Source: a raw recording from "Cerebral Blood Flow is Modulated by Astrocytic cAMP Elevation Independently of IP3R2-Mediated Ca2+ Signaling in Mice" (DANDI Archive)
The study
The authors ask whether a rise in astrocyte cAMP changes brain vessel diameter, and whether this needs calcium release through IP3R2. bPAC, a bacterial enzyme that makes cAMP under blue light, is expressed in mouse cortical astrocytes by AAV. Astrocyte cAMP, astrocyte calcium or labelled plasma is imaged.

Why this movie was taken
One of several cAMP recordings with a 25 ms blue pulse; not selected for what it shows, so it may be uneventful. Male C57BL/6j mouse, 11 weeks, ketamine-xylazine anaesthesia; somatosensory cortex from above, one-photon macroscope, 560 nm excitation. Left: Pink Flamindo fluorescence in astrocytes, brighter as cAMP rises; vessels are dark, single cells unresolved. Right: smoothed change from the first 18 s, -4% (black) to +4% (white), mid-grey none. Blood volume, movement and bleaching also alter brightness; motion and bleaching are uncorrected. The clip runs 0 to 119.2 s, 150 frames about 0.8 s apart, each averaging 4 raw frames (5 per s), excerpted from a longer recording. The pulse is expected at about 19 s, a time taken from the study's other recordings, not stored or clearly visible here. Scale not recorded; the view may be rotated or mirrored.

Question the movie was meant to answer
Does the astrocyte cAMP signal change after a 25 ms blue-light pulse, and if so when, where and for how long?

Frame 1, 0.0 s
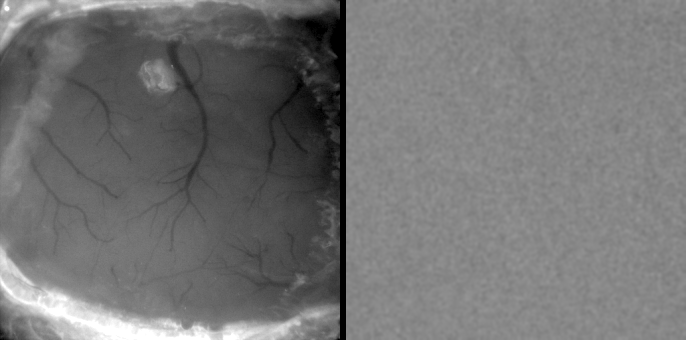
Astrocytes across the somatosensory cortex are at rest here, before the expected blue pulse. Each astrocyte contacts synapses with its fine processes and wraps vessels with its endfeet, so it can link neuronal activity to blood flow. Its cAMP normally rises when Gs-coupled receptors, such as those for noradrenaline, drive adenylyl cyclase, and falls as phosphodiesterases break it down. bPAC bypasses the receptors: blue light makes it convert ATP to cAMP inside the astrocyte. This recording tests whether a 25 ms pulse produces a measurable rise; the wider study asks whether such a rise alters vessel diameter and needs IP3R2 calcium release.

Pink Flamindo gives a diffuse glow that pools many unresolved astrocytes, probably weighted toward superficial cortex. Branching surface vessels cross it as dark trees, because haemoglobin absorbs light near the 560 nm excitation. The bright patch beside the largest vessel is of unknown origin and cannot be read as high cAMP.

The change map is almost even, with only fine grain and no patch or vessel pattern clearly standing out, so no local cAMP event is evident. That is partly expected, since this frame belongs to its own 18 s baseline, and the map cannot give the absolute resting cAMP level.

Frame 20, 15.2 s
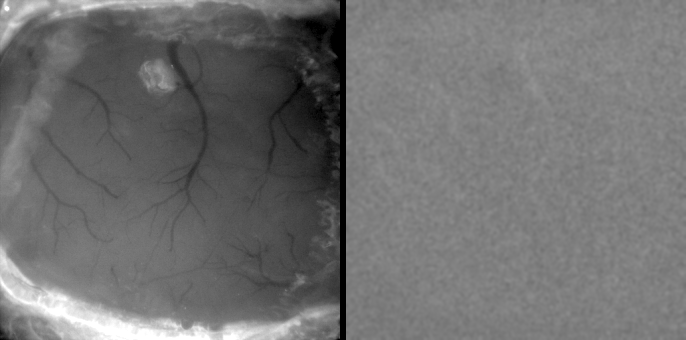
The astrocyte population shows no sustained or local rise in cAMP through the first 15 s, as expected before the blue pulse. Mean Pink Flamindo brightness wavers by about 0.3% within a few seconds, on a slow downward drift of about 0.02% per second. The bright patch and the bright window margin waver and drift with the cortex, so lamp variation or another change affecting the whole view explains this better than cAMP, which would build and persist where astrocytes carry sensor. The lack of any build-up suggests that the 560 nm imaging light is not noticeably driving bPAC, whose flavin domain absorbs at about 350 to 520 nm. Wild-type bPAC can raise resting cAMP even in the dark [PMC8522238], and such constant activity would be hidden in the baseline.

The surface vessels supply the structured change. Dark traces appear along several trees at 6.4 s and again at 13.6 s, then give way to a faint bright streak on the largest vessel by 15.2 s. Because trees running in different directions darken together, a passing rise in absorbing blood is more likely than a sideways shift or endfoot cAMP. No vessel visibly changes calibre. A later response must exceed these fluctuations, outlast them, and set the cortex apart from the patch and margin.

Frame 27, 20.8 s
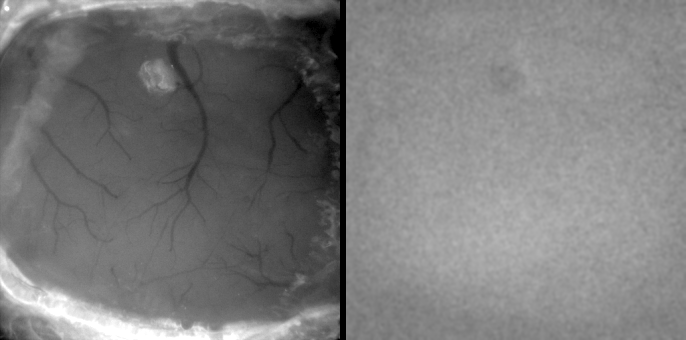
Astrocytes across the cortex probably begin accumulating cAMP at about 19.2 s, when the blue pulse is expected. At 19.2 s the cortex around and beyond the far branches of the largest vessel is already about 0.3% brighter than the bright patch and the cortex upstream allow, and the lead over the patch grows to 0.6% at 20.0 s and 0.9% at 20.8 s. Cortex upstream brightens less. This build-up fits bPAC, whose lit state outlasts a 25 ms flash and keeps making cAMP for seconds. The uneven spread could reflect bPAC or sensor expression, or where the blue light fell.

The whole view, including the patch and window margin, also recovers by roughly half a percent from a dip at 18.4 s, so only the cortical excess is evidence for cAMP. That excess argues against a uniform lamp change, and the patch's small share suggests it holds little responsive sensor. Pulse light leaking into the image should vanish after one frame. Blue-induced switching of the sensor's mApple-based fluorophore should jump and then relax, and in HeLa cells blue light alone barely changed Pink Flamindo without bPAC [PMC5544736]. A fall in blood volume remains possible, so persistence matters.

The dark traces at 18.4 and 19.2 s follow several vessels, as they did before the pulse, and are gone by 20.8 s, favouring a fluctuation in absorbing blood over endfoot cAMP.

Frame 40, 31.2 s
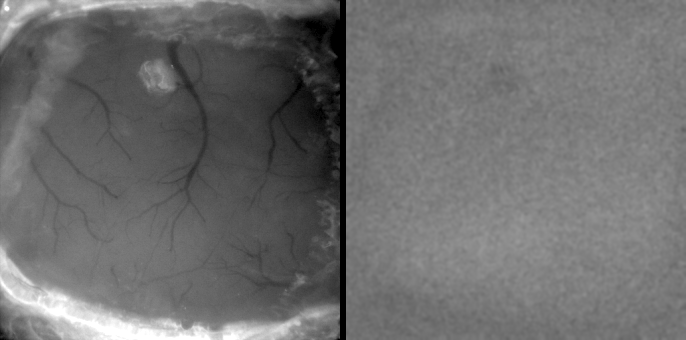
Astrocyte cAMP probably peaks and then falls slowly over these 10 s. In the cortex beyond the far branches of the largest vessel, Pink Flamindo climbs to about 1.1 to 1.2% above the bright patch and window margin at 23 to 25 s, then declines. At 31.2 s roughly 0.65% remains, more than half the peak. In the raw signal the remnant looks fainter because the whole view is dimming at the same time. The cortex upstream responds more weakly but falls on a similar course, so it probably disappears first because its response is smaller, not because cAMP is cleared faster there. Phosphodiesterases would remove cAMP as bPAC returns to its dark state, so a brief pulse gives a transient.

In this study's other recordings, including two other mice, the response also peaks in the same part of the view. That favours the place where the blue or imaging light is strongest, although matched virus injections could give the same pattern.

Several seconds of persistence rule out pulse light leaking into the image, and the further rise after 20.8 s fits cAMP build-up better than fluorophore switching. The dark traces along the vessels at 22.4 s coincide with a dip in the whole view and vanish by 24 s. The largest vessel's width stays within about 1% of its earlier value, so no dilation is detected.

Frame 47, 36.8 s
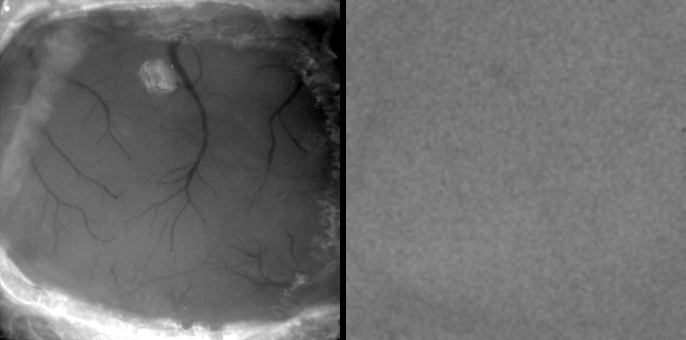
Astrocyte cAMP is probably still returning toward its pre-pulse level. Measured against the bright patch and window margin, the Pink Flamindo excess beyond the far branches of the largest vessel passes half its peak at about 32 to 33 s and is still about a third of it at 36.8 s, although the raw view by then looks almost even. The fall is roughly exponential with a time constant near 10 s. This fits bPAC switching off while phosphodiesterases clear the cAMP: in cultured neurons, a cAMP-gated current after a 50 ms flash of bPAC fell by half in about 10 s [PMC8522238].

The whole view dims at 33.6 s, recovers by about 36 s and dims again at 36.8 s. The patch and window margin join in, so lamp variation or another change affecting the whole view explains most of this, and it hides the tail without ending it. The bright streak along the upper largest vessel comes and goes at similar times, as it did before the pulse; changing absorption by blood is more likely than endfoot cAMP. The patch stays slightly dimmer than its surroundings, mainly because the surrounding cortex is still raised. Vessel calibre does not visibly change.

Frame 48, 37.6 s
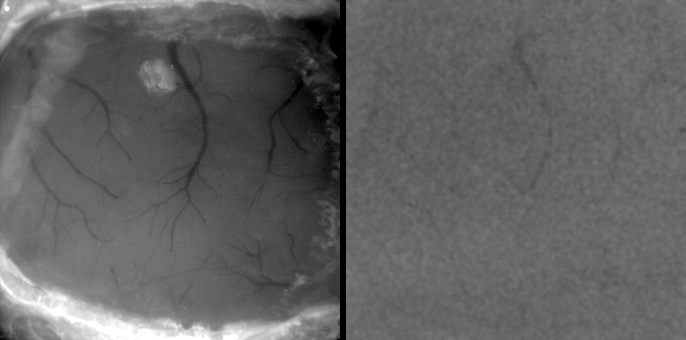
Astrocyte cAMP probably did not change measurably over this 0.8 s, although Pink Flamindo dims by a further 0.7% or so, to nearly 1% below baseline. The drop is almost even and extends past the cortex over the bright patch (about 0.7%) and the window margin (about 0.5%). Phosphodiesterases clearing cAMP should dim most the zone that responded, and over several seconds. Instead that zone keeps the same lead over the patch, about 0.4%, before and after the step, so a tail of the cAMP response probably persists beneath it. A uniform step points to lamp variation or another change affecting the whole view.

The surface vessels add their own signal: dark traces now follow the largest vessel, with fainter ones along other trees, as at the earlier dips. More absorbing blood would explain them. A sideways shift would not, because vessels running in different directions darken together without paired bright edges. Vessel calibre shows no clear change. The step is over half the size of the cAMP response, so the raw brightness of the cortex alone cannot show when that response ends; comparison with the patch can.

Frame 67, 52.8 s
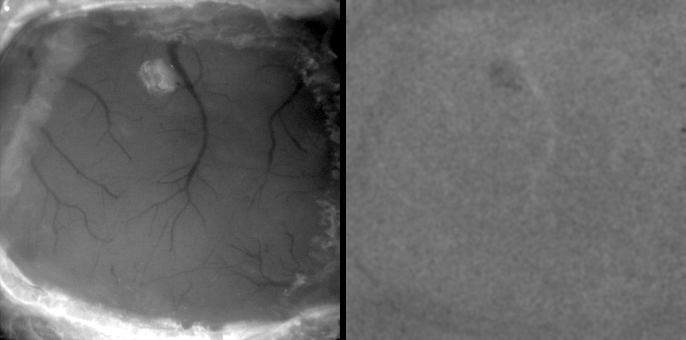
Astrocytes show no second cAMP rise, and the earlier response fades into the noise during this interval. The zone beyond the largest vessel's far branches still leads the bright patch and window margin by about 0.2% at 40 to 44 s, but its lead over the cortex upstream has gone by about 47 s. The response therefore lasted roughly 25 s, fitting bPAC back in its dark state and phosphodiesterases having cleared most of the extra cAMP. A small residue could remain undetected.

The whole view meanwhile alternates, brighter at 40, 48 and 52.8 s and dimmer at 42.4 and 49.6 to 51.2 s, too reversible for slow cAMP turnover. The patch varies about as much as the cortex and the window margin follows, so lamp variation or another change affecting the whole view remains the best explanation. The bright streak along the largest vessel strengthens in the brighter frames and fades in the dimmer ones, so blood absorption may share the rhythm, perhaps through breathing. The vessels show no clear calibre change.

The patch stays distinctly dim against the cortex by 52.8 s, consistent with bleaching of bright material rather than a local fall in cAMP.

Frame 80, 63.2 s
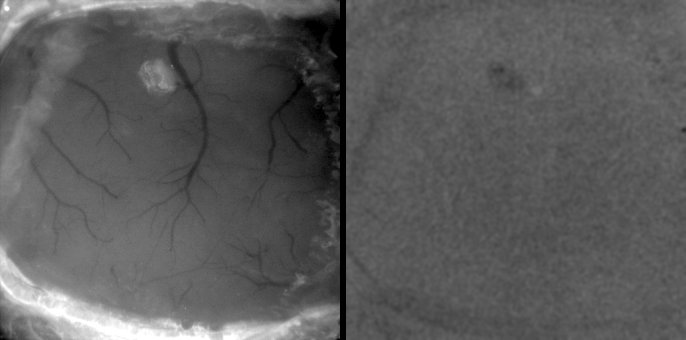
Astrocytes show no new cAMP rise, and the cortex ends about 1.2% below its starting Pink Flamindo level. The dimming is irregular, with a drop at 56 s, a rebound at 57.6 s, low levels from 60 to 61.6 s, a brief recovery at 62.4 s and another drop at 63.2 s. The bright patch and window margin follow these swings and the slow decline almost equally. Lamp variation or another whole-view change therefore probably drives the swings, and lamp drift or bleaching of fluorescent material in general the decline. The once-responsive cortex beyond the largest vessel's far branches now looks about 0.1% dimmer than the cortex upstream, a difference barely above noise; bleaching or more absorbing blood would explain it as well as cAMP falling below rest.

The largest vessel's bright streak stays clear at 60 and 61.6 s while the cortex is dim, then nearly vanishes by 63.2 s. Streak and cortical brightness therefore do not always vary together and probably have partly separate causes. Fainter streaks on neighbouring trees come and go with it. Because the image does not measurably shift sideways, changing absorption by blood is more likely than movement across the view. No vessel clearly changes calibre.

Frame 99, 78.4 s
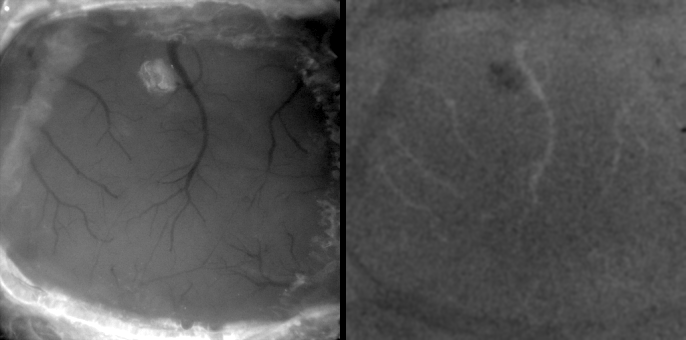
Astrocytes show no new cAMP rise, and Pink Flamindo drifts lower, ending about 1.7% below its starting level. The largest single excursion is a jump of almost 0.9% between 67.2 and 68.8 s, lost again by 69.6 s; the bright patch and window margin share it, and cAMP could hardly rise and be cleared so fast, so it is not a second response. The once-responsive cortex beyond the largest vessel's far branches is now dimmer than cortex upstream by almost 0.2%. Uneven bleaching would explain this gradient, as would more absorbing blood; cAMP falling below rest is possible but cannot be separated from them.

The surface vessels supply the most structured change. Bright streaks follow several trees at 64.8 to 65.6 s, collapse at 67.2 s, return by 68.8 s, peak at 71.2 s, nearly vanish at 73.6 s and are back by 75.2 to 76 s and at 78.4 s. Vessels running in different directions brighten together, so a sideways shift is unlikely. Their contrast changes several times more than the texture of bone and patch, and as much in coarse as in fine detail, so less absorbing blood fits better than a focus change. Breathing or pulse, sampled slowly, could produce this on-off pattern. No vessel visibly changes calibre, so the streaks are not evidence of a cAMP-driven vascular response.

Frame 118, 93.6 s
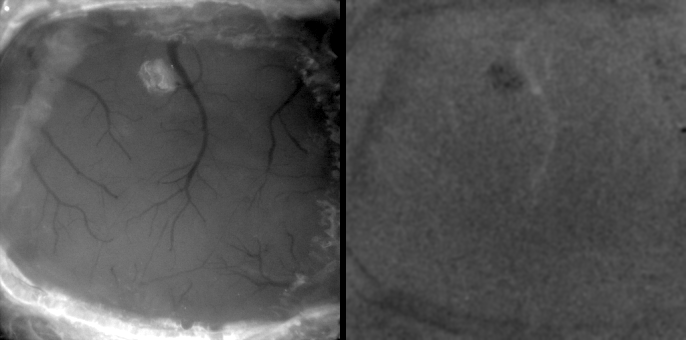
Astrocytes show no new cAMP rise. Pink Flamindo stays about 1.5 to 2% below its starting level, with a brief brightening at 88 to 88.8 s and a dip at 91.2 s that are too quick to be clearance and renewal of cAMP, and that the bright patch and window margin share. The once-responsive cortex beyond the largest vessel's far branches stays 0.1 to 0.3% dimmer than cortex upstream throughout, including both 86.4 and 91.2 s. A lasting gradient fits uneven bleaching best; more absorbing blood or cAMP slightly below rest cannot be excluded.

Several vessel trees brighten together at 81.6 to 83.2 s and at 88.8 s; the streaks weaken at 80 s and nearly vanish at 86.4 to 87.2 s and at 91.2 s. This shared recurrence, every 4 to 6 s here, fits changing absorption by blood, perhaps from breathing or pulse sampled too slowly; rhythmic vessel tone remains possible. Endfoot cAMP would hardly reverse so repeatedly without new stimulation. A faint trace persists along the largest vessel next to the bright patch. No vessel clearly changes calibre.

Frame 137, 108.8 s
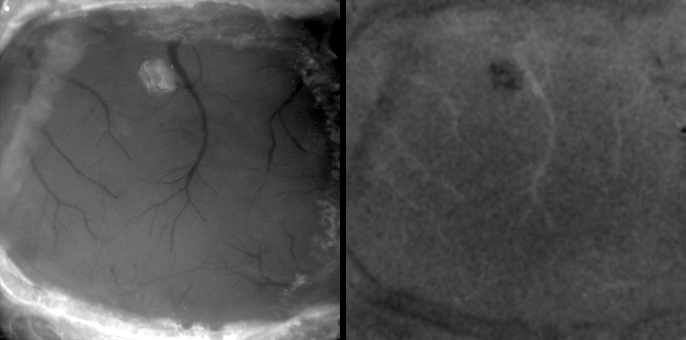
Astrocytes show no renewed cAMP rise; Pink Flamindo lies about 2% below its starting level, lowest at 103.2 s at about 2.4%. The window margin and bright patch fall at least as far, so most of this drift is not astrocyte cAMP; lamp drift or general bleaching would explain it. The once-responsive cortex beyond the largest vessel's far branches remains about 0.2% dimmer than the cortex upstream. Lasting, uneven bleaching is the simplest explanation, though cAMP slightly below rest cannot be excluded.

The vessels again change together. At 96 to 96.8 s bright streaks follow nearly every tree, down to the largest vessel's fine branches; they weaken by 99.2 s, return at 101.6 s, fade at 103.2 s, return at 104.8 to 105.6 s, fade again at 107.2 to 108 s and are back at 108.8 s. The spacing is about 4 s, though sampling every 0.8 s could disguise a faster rhythm such as breathing. The cortex between them brightens little from 95.2 to 96.8 s, so a general fall in tissue blood fits poorly; less absorbing blood in the surface vessels alone fits better. Sustained endfoot cAMP would not reverse so repeatedly, and no vessel clearly changes calibre.

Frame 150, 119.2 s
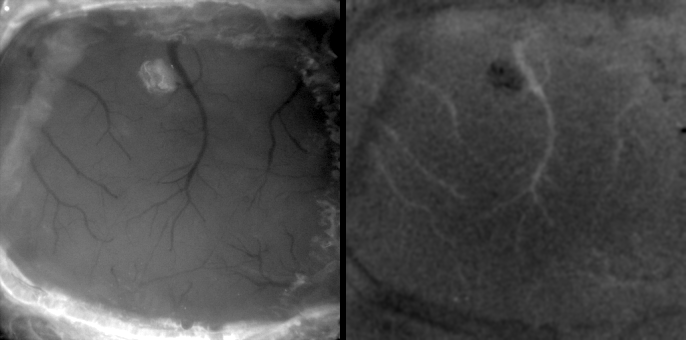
Astrocytes show no second cAMP rise before the clip ends. Pink Flamindo sits about 2.2% below its starting level. Within the cortex it is lowest beyond the largest vessel's far branches, where the response was strongest, which fits lasting bleaching better than cAMP held below rest. The bright window margin and patch have dimmed slightly more, so most of the drift is not specific to astrocytes.

The surface vessels keep switching together: streaks follow most trees at 110.4, 116 and 119.2 s, nearly vanish at 113.6 s and weaken at 117.6 s. Cortical brightness is similar at 113.6 and 116 s, so the streaks need no matching tissue change. Changing blood absorption, perhaps with breathing, remains likelier than endfoot cAMP, and no vessel clearly changes calibre.

Overall, the astrocytes probably made one small cAMP transient: a broad rise beginning at about 19.2 s, peaking at 23 to 25 s at a little over 1% in the far-branch cortex, down to half by about 32 to 33 s and lost in the noise by about 44 to 48 s. Raw swings approach that size, but they cover the patch and margin too. Measured against these, the response stands far above the pre-pulse scatter; its very end remains uncertain.

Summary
Cortical astrocytes carrying bPAC make cAMP when blue light activates the enzyme; phosphodiesterases then remove it. Pink Flamindo reports the balance pooled over many cells. From 0 to 18 s the astrocytes showed no sustained rise. From about 19.2 s, near the expected pulse, the cortex brightened relative to the bright patch and window margin. The excess peaked at 23 to 25 s, a little over 1% in cortex beyond the largest vessel's far branches. It was still over half its peak at 31.2 s and about a third at 36.8 s, and was lost in noise by about 44 to 48 s. The time constant near 10 s fits bPAC's return to its dark state plus cAMP breakdown; a cAMP-gated current after a 50 ms bPAC flash halved in about 10 s in cultured neurons [PMC8522238].

No second rise followed. The cortex drifted to about 2.2% below its starting level by 119.2 s, but the margin and patch dimmed as much, so lamp drift or general bleaching probably dominates. The swings of several tenths of a percent also cover the whole view. Streaks along several vessel trees repeatedly appeared and vanished together, most clearly from about 65 s. No vessel visibly changed calibre: where width could be followed along the largest vessel it stayed within about 1% at 24 to 32 s and 3% overall.

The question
The movie answers this fairly well for the sensor signal. It rose once, beginning at about 19.2 s, highest at 23 to 25 s, half gone by 32 to 33 s and detectable for roughly 25 s. The rise was broad, strongest beyond the largest vessel's far branches; weaker areas followed a similar course. The excess over patch and margin is about twenty times its pre-pulse scatter, whereas swings such as the 37.6 s drop leave it unchanged. A rise of similar timing and place appears in another recording of this mouse and in two other mice. A fourth mouse, with much stronger drift, shows no clear rise of this kind. Still, the pulse time is inferred, blood is uncorrected, and there is no no-pulse or bPAC-free control, so the cause is probable, not proven, and the end is approximate.

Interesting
1. The cortex that responded most is also the cortex that later dimmed most. Three recordings, from this and two other mice, peak in the same part of the view, so light delivery is a likely cause; matched virus injections are the alternative. Confident of the overlap, moderately sure of the cause. Test: measure both illumination profiles, move the window under the beam, and map expression by histology.

2. Vessel streaks strengthen over the movie yet switch off within seconds, often about every 4 s. The slow part arises because the largest vessel dims less than nearby tissue, about 1.1% against 1.9% at 119.2 s. The fast part changes vessel contrast far more than bone texture, equally in coarse and fine detail and without sideways shift, favouring blood absorption over focus. Confident of the pattern, moderately sure of blood. Test: record breathing and pulse, image faster, and measure diameter with labelled plasma.

3. The patch beside the largest vessel barely joined the response and dimmed about as much as the window margin. It may be autofluorescent meningeal or injured tissue, or a dense virus-injection site with unresponsive sensor. Low confidence. Test: spectral imaging and histology.

